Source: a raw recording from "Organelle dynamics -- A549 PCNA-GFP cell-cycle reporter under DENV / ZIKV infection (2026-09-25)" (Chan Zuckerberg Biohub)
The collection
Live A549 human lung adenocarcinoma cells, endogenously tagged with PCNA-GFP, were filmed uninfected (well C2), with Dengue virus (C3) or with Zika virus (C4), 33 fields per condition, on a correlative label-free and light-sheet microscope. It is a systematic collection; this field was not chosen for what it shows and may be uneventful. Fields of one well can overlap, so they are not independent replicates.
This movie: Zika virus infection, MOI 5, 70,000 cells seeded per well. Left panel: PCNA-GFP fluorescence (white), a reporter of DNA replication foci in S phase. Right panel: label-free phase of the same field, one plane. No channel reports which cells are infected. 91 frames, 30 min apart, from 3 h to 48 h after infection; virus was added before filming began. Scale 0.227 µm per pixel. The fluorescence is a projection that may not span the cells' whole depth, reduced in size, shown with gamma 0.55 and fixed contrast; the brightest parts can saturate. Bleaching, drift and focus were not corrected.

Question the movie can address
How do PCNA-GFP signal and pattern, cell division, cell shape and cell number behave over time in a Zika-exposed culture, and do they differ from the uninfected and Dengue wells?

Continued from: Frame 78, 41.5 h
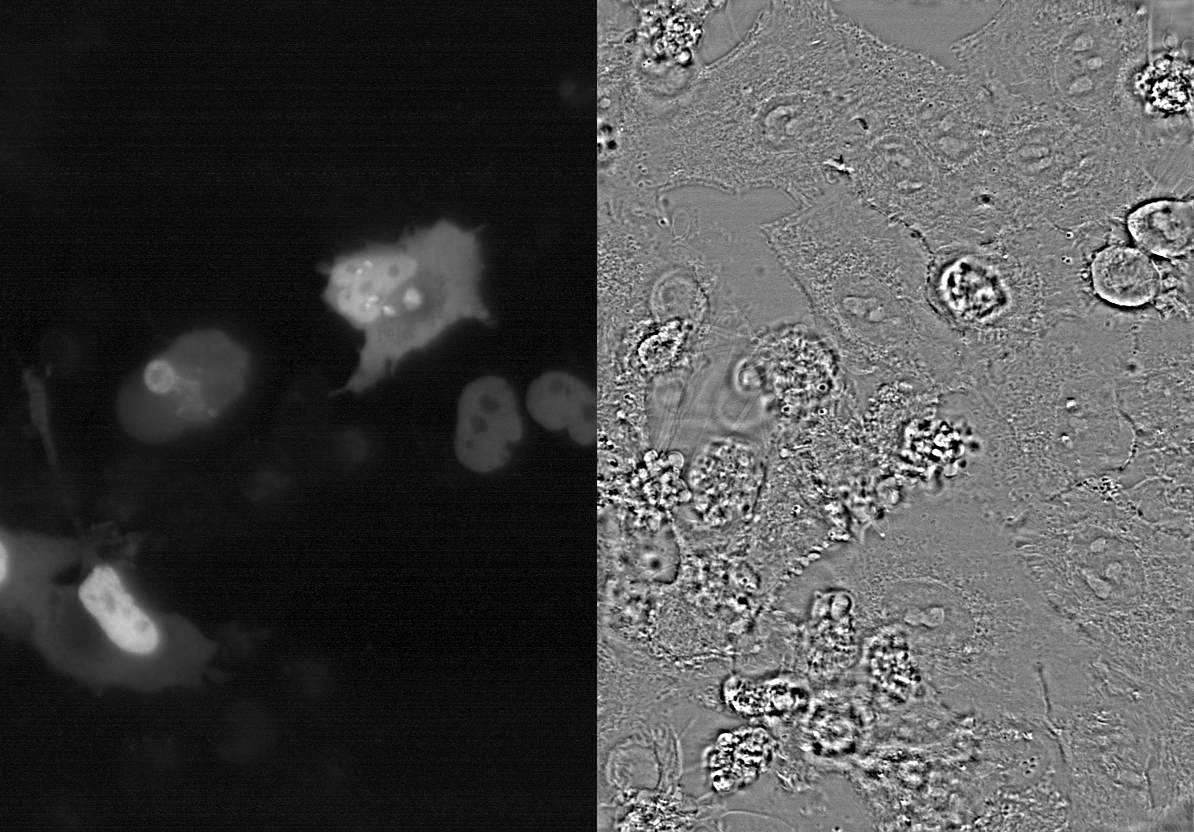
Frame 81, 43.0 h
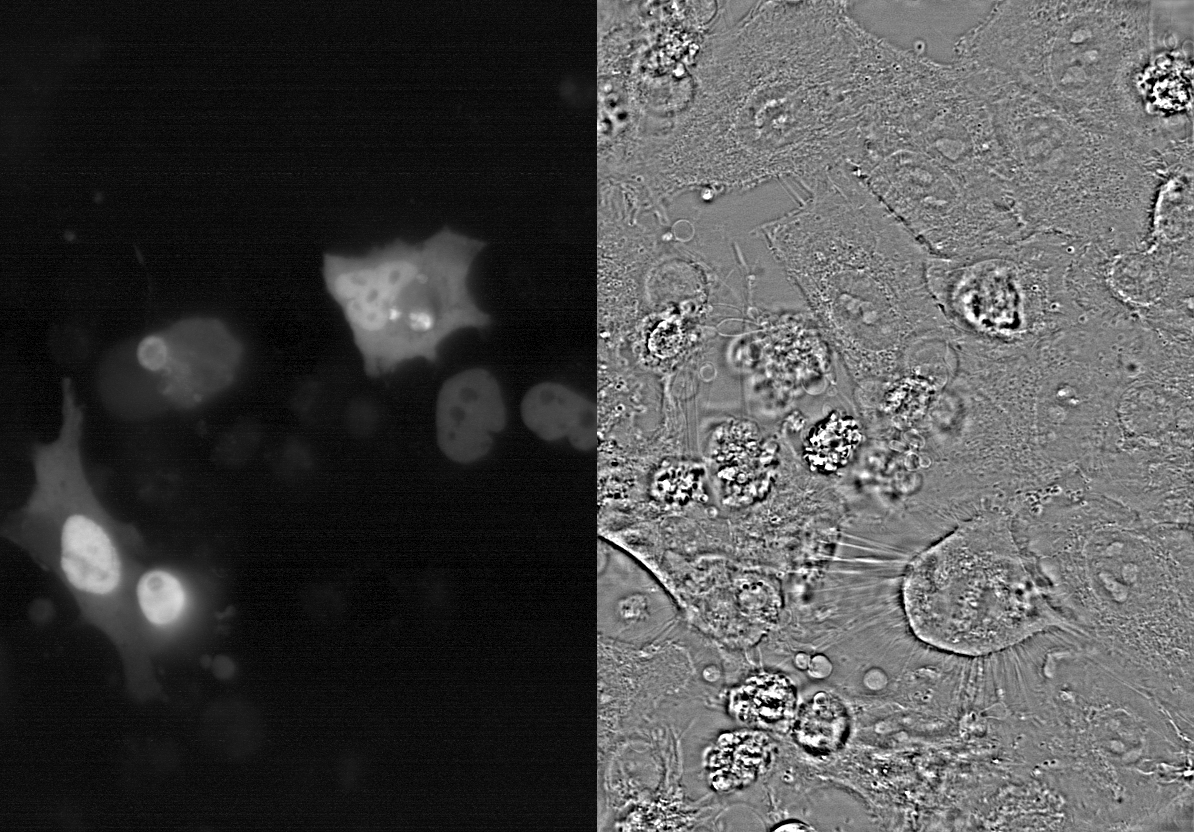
The migrating tagged cell, whose replication foci had faded by 40.5–41.5 h, now appears to die. At 42 h its lamella collapses, the cell blebs and its nucleus becomes small, bright and indented. By 43 h the nucleus is a smooth, compact body with one round PCNA-poor inclusion, and little cytoplasmic PCNA remains around it. Nuclear condensation fits apoptosis, with cytosolic protein perhaps leaking through a failing membrane, but this nucleus has not fragmented as the earlier two did. Clamps had largely unloaded before it condensed, but whether S phase was complete is unknown. A tagged neighbour spreads beside it with an intact nucleus.

The untagged round pair flattens from 42 h, supporting completed cytokinesis. Elsewhere, a broad untagged cell retracts between 42.5 and 43 h onto radiating retraction fibres; mitotic rounding, transient contraction or early death all fit.

The dead daughter's PCNA fragments gather beside her sister's nucleus, compatible with engulfment but not proof. The three surviving daughters remain focus-free about 18.5 h after division, strengthening the case for G1 delay or arrest.

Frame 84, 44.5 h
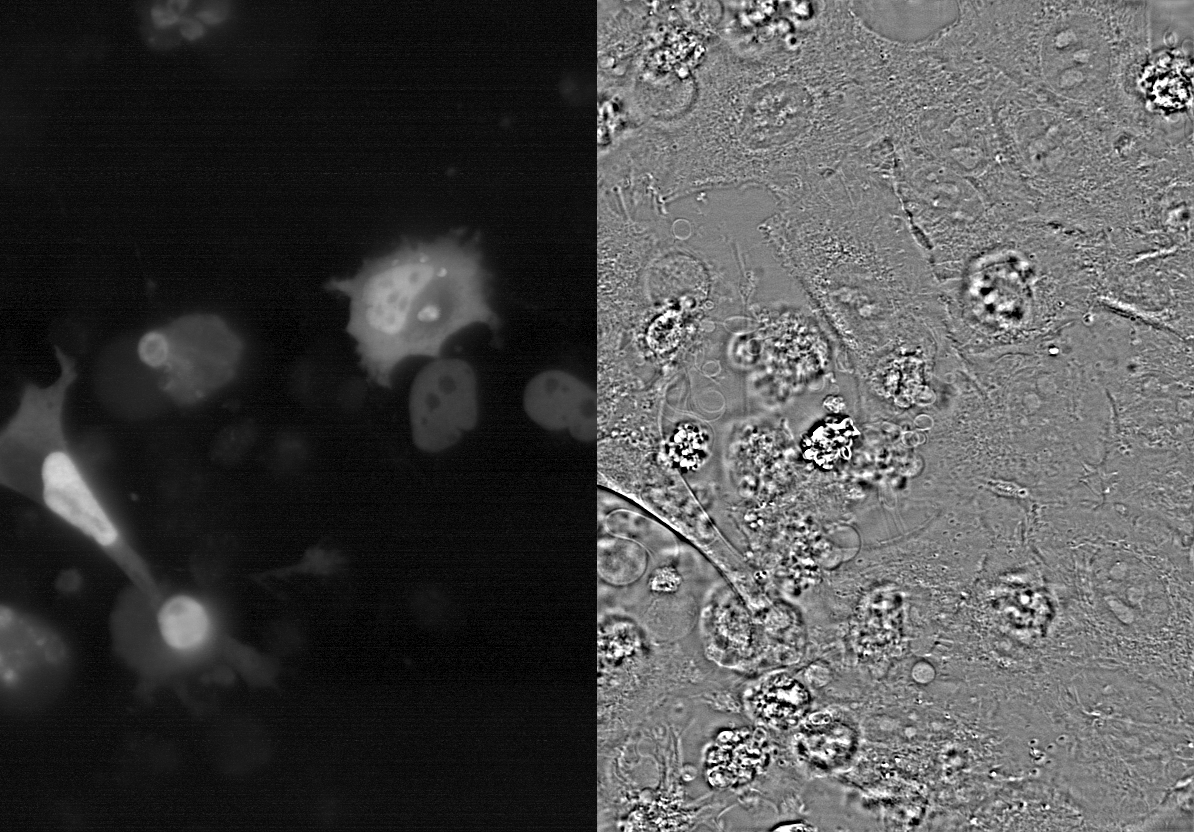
Death continues to spread, probably taking the broad cell that had retracted at 43 h. By 43.5 h its rounded outline has gone and blebbed, granular bodies lie in its place, so early death now fits better than mitosis, though re-spreading cannot be excluded. Granular bodies with patchy, faint PCNA also enter at two field edges, probably more dying cells.

The compact nucleus stays smooth and unfragmented. Thin PCNA-containing processes and a faint rounded cytoplasm surround it from 43.5 h, which weakens my suggestion of leakage, although some may belong to the neighbour. That neighbour migrates away, its nucleus stretched into a taper and its tail still ending at the compact cell, as if rear adhesion resists traction.

The sister carrying the dead daughter's fragments retracts into a spiky, ragged outline at 44–44.5 h, perhaps early stress. Her nucleus is intact, while the fragments dim, compatible with digestion, movement or bleaching. The three surviving daughters remain focus-free about 19.5 h after division.

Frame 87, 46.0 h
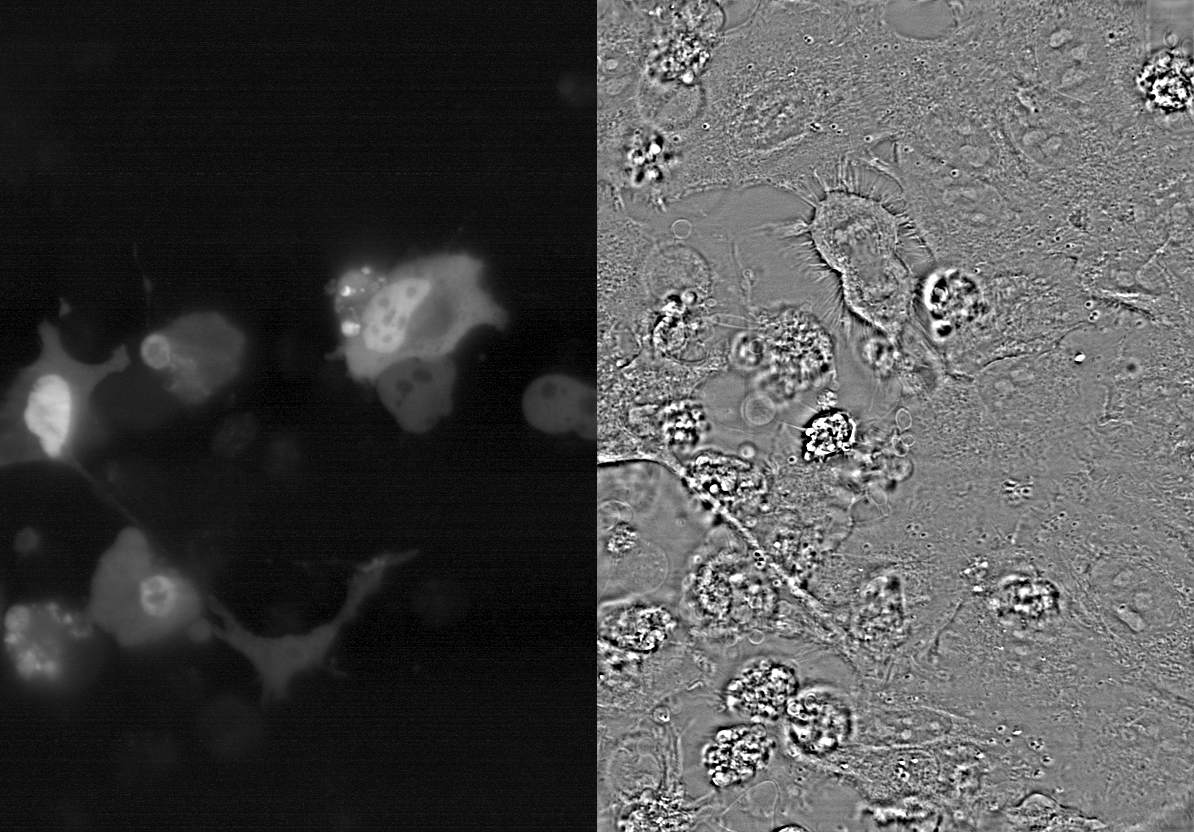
The compact nucleus abruptly loses its hold on PCNA between 44.5 and 45 h. The nucleus dims to a shell around PCNA-poor material while the rounded cytoplasm brightens, so the nuclear envelope barrier has probably failed while the plasma membrane still retains protein. The earlier S-phase corpse reached a similar shell-like state, suggesting a shared late stage of death. Beyond this cell a branched, PCNA-containing process lengthens by 45.5 h, its base tapering to the dead cell's margin in projection. It lies beyond the tail of the live migrating neighbour, which runs to the same spot, so its owner is uncertain; with no nucleus resolved, it may be a still-motile cytoplasmic fragment or another cell.

The sister of the dead daughter re-spreads with a smoother outline. The PCNA fragments and refractile corpse shift together to her margin, and the fragments brighten, favouring surface attachment over the engulfment and digestion I considered. The three surviving daughters remain focus-free about 21.5 h after division.

A broad untagged cell contracts by 46 h into a waisted shape on dense retraction fibres; transient contraction, mitosis or early death remain possible. Another tagged cell with scattered PCNA clumps enters, probably dying.

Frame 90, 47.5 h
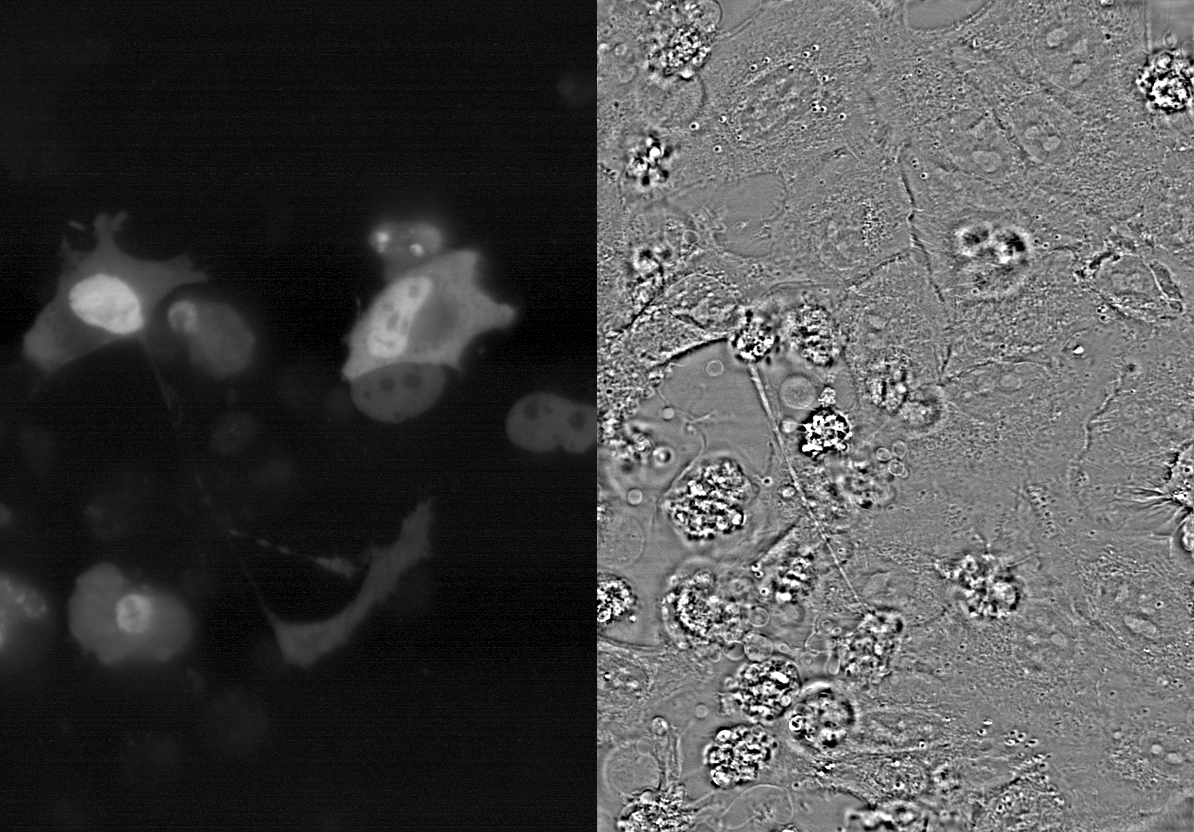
The live migrating cell probably owns the branched process. As its nucleus moves away and relaxes from a taper to an oval, its tail is drawn into a straight strand that by 47 h bypasses the dead cell and forks toward the process, with one fork beaded by 47.5 h. The process is most likely a trailing cytoplasmic region with no visible nucleus, held by adhesions that resist traction. Its PCNA would be the cytosolic pool. The dead cell keeps its PCNA shell and diffuse cytoplasmic signal.

The waisted untagged cell re-spreads by 46.5 h, favouring transient contraction, though rapid division cannot be excluded. Another cell rounds on retraction fibres at the edge at 47.5 h.

The dead daughter's fragments move with the corpse beyond her sister's margin, further favouring surface attachment over engulfment. The three surviving daughters remain focus-free about 23 h after division.

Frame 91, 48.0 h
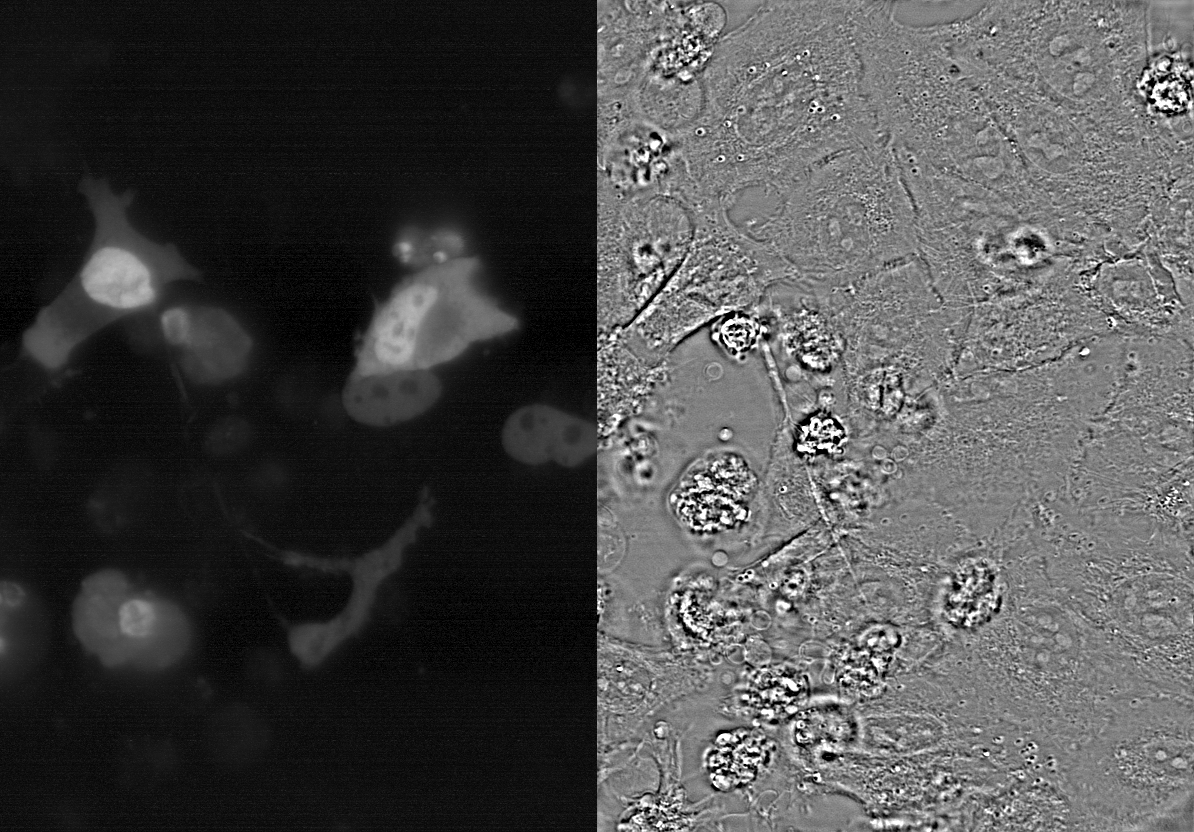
The migrating tagged cell may be losing its link to its trailing cytoplasm. At 47.5 h the strand ran up to the tip of its nucleus; by 48 h it can be followed only to below the older S-phase corpse, so it has thinned out of detection or snapped under traction. The beaded fork now forms a continuous, thicker branch into the nucleus-free process, as if stretched cytoplasm is flowing back into it. The migrating cell narrows and its nucleus rounds further, with crease-like mottling but no clear foci.

The cell that rounded at the edge at 47.5 h is no longer round there, so it has re-spread or left view. The three surviving daughters remain focus-free about 23.5 h after division, while the more recently dead cell keeps its PCNA shell.

Over 48 h this field moved from normal cycling to prolonged non-replication in these daughters and rising death, one cell dying amid a 22 h S phase. The deaths fit cytotoxicity: three uninfected fields stayed nearly free of corpses, while a Dengue and a second Zika field also filled with them. The missing S phase is weaker evidence, since two uninfected sisters also stayed focus-free for 38 h. No marker shows which cells are infected.

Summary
PCNA loads onto DNA during S phase and unloads afterward, so its foci time each tagged cell's replication. Early on, this Zika-exposed culture cycled normally. A cell in late S at 3 h divided by 5.5 h; its two daughters entered S after about 4.5 and 7 h, replicated for about 11 and 9.5 h, and both divided around 24 h, so replication, spindle and cytokinesis still worked. The four granddaughters showed no foci again: one died at 37.5–38 h and three stayed smooth to 48 h, about 23.5 h after division, suggesting G1 delay or arrest.

Probable deaths began around 19–24 h and spread after 33 h, as cells contracted, blebbed and detached. One tagged cell entered S at 14 h, was still replicating at 36 h and broke up by 36.5 h. Another lost its foci by about 41 h, condensed its nucleus at 42–43 h, then lost nuclear PCNA retention by 45 h, probably through envelope failure. Survivors stayed motile, and an untagged cell probably divided at 41.5 h.

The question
Partly. PCNA moved through normal S-phase patterns to 24 h, then stayed diffuse in three surviving granddaughters, while two other cells replicated until 36 and about 40 h. Divisions were seen at 3, 4.5, 5.5, 13.5, 15.5 and 24 h and probably 41.5 h. Flat cells gave way to many blebbed bodies by 36 h; migration and drifting corpses prevent a reliable count.

Three uninfected fields became more confluent and stayed nearly free of blebbed corpses to 48 h, with cells still dividing at 37–44 h and replicating at 48 h. A second Zika field and one Dengue field filled with corpses, and cells born there at about 8–13 h showed no later S phase. Cell death therefore differs from the uninfected fields, and Dengue looks similar, but each condition is one well and infection is unmarked. Elsewhere, A549 were reported to die by apoptosis 48 h after high-dose Zika (PMC7349056).

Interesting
A PCNA-poor zone indented one granddaughter's nucleus from about 27.5 h, some 10 h before she died. It turned granular in phase, so vesicles or remodelled ER fit better than one clear vacuole; her sister carried a fainter zone and survived. The sequence is clear, its cause uncertain. Staining for ER, lysosomes, NS3 and double-stranded RNA would test it.

G1 lengthened within one family, from 4.5–7 h to over 23 h. Stress signalling through p21 (PMC5364389), crowding or infection could explain it. Infection is not required: uninfected daughters took roughly 8–18 h, and one pair stayed focus-free for 38 h. Tracking p21 and CDK2 in all wells would test it.

S phase lasted 22 h in the cell that died at 36.5 h, twice that of its neighbours. A large nucleus in an uninfected field also stayed focal for 21 h without dying, so slow replication is not specific to Zika; ploidy is a possible cause. DNA content and replication-stress markers would test it.

Two dying cells ended with PCNA as a shell around a dark core, perhaps a shared late stage after envelope failure. Imaging lamin, DNA and caspase activity would test it.

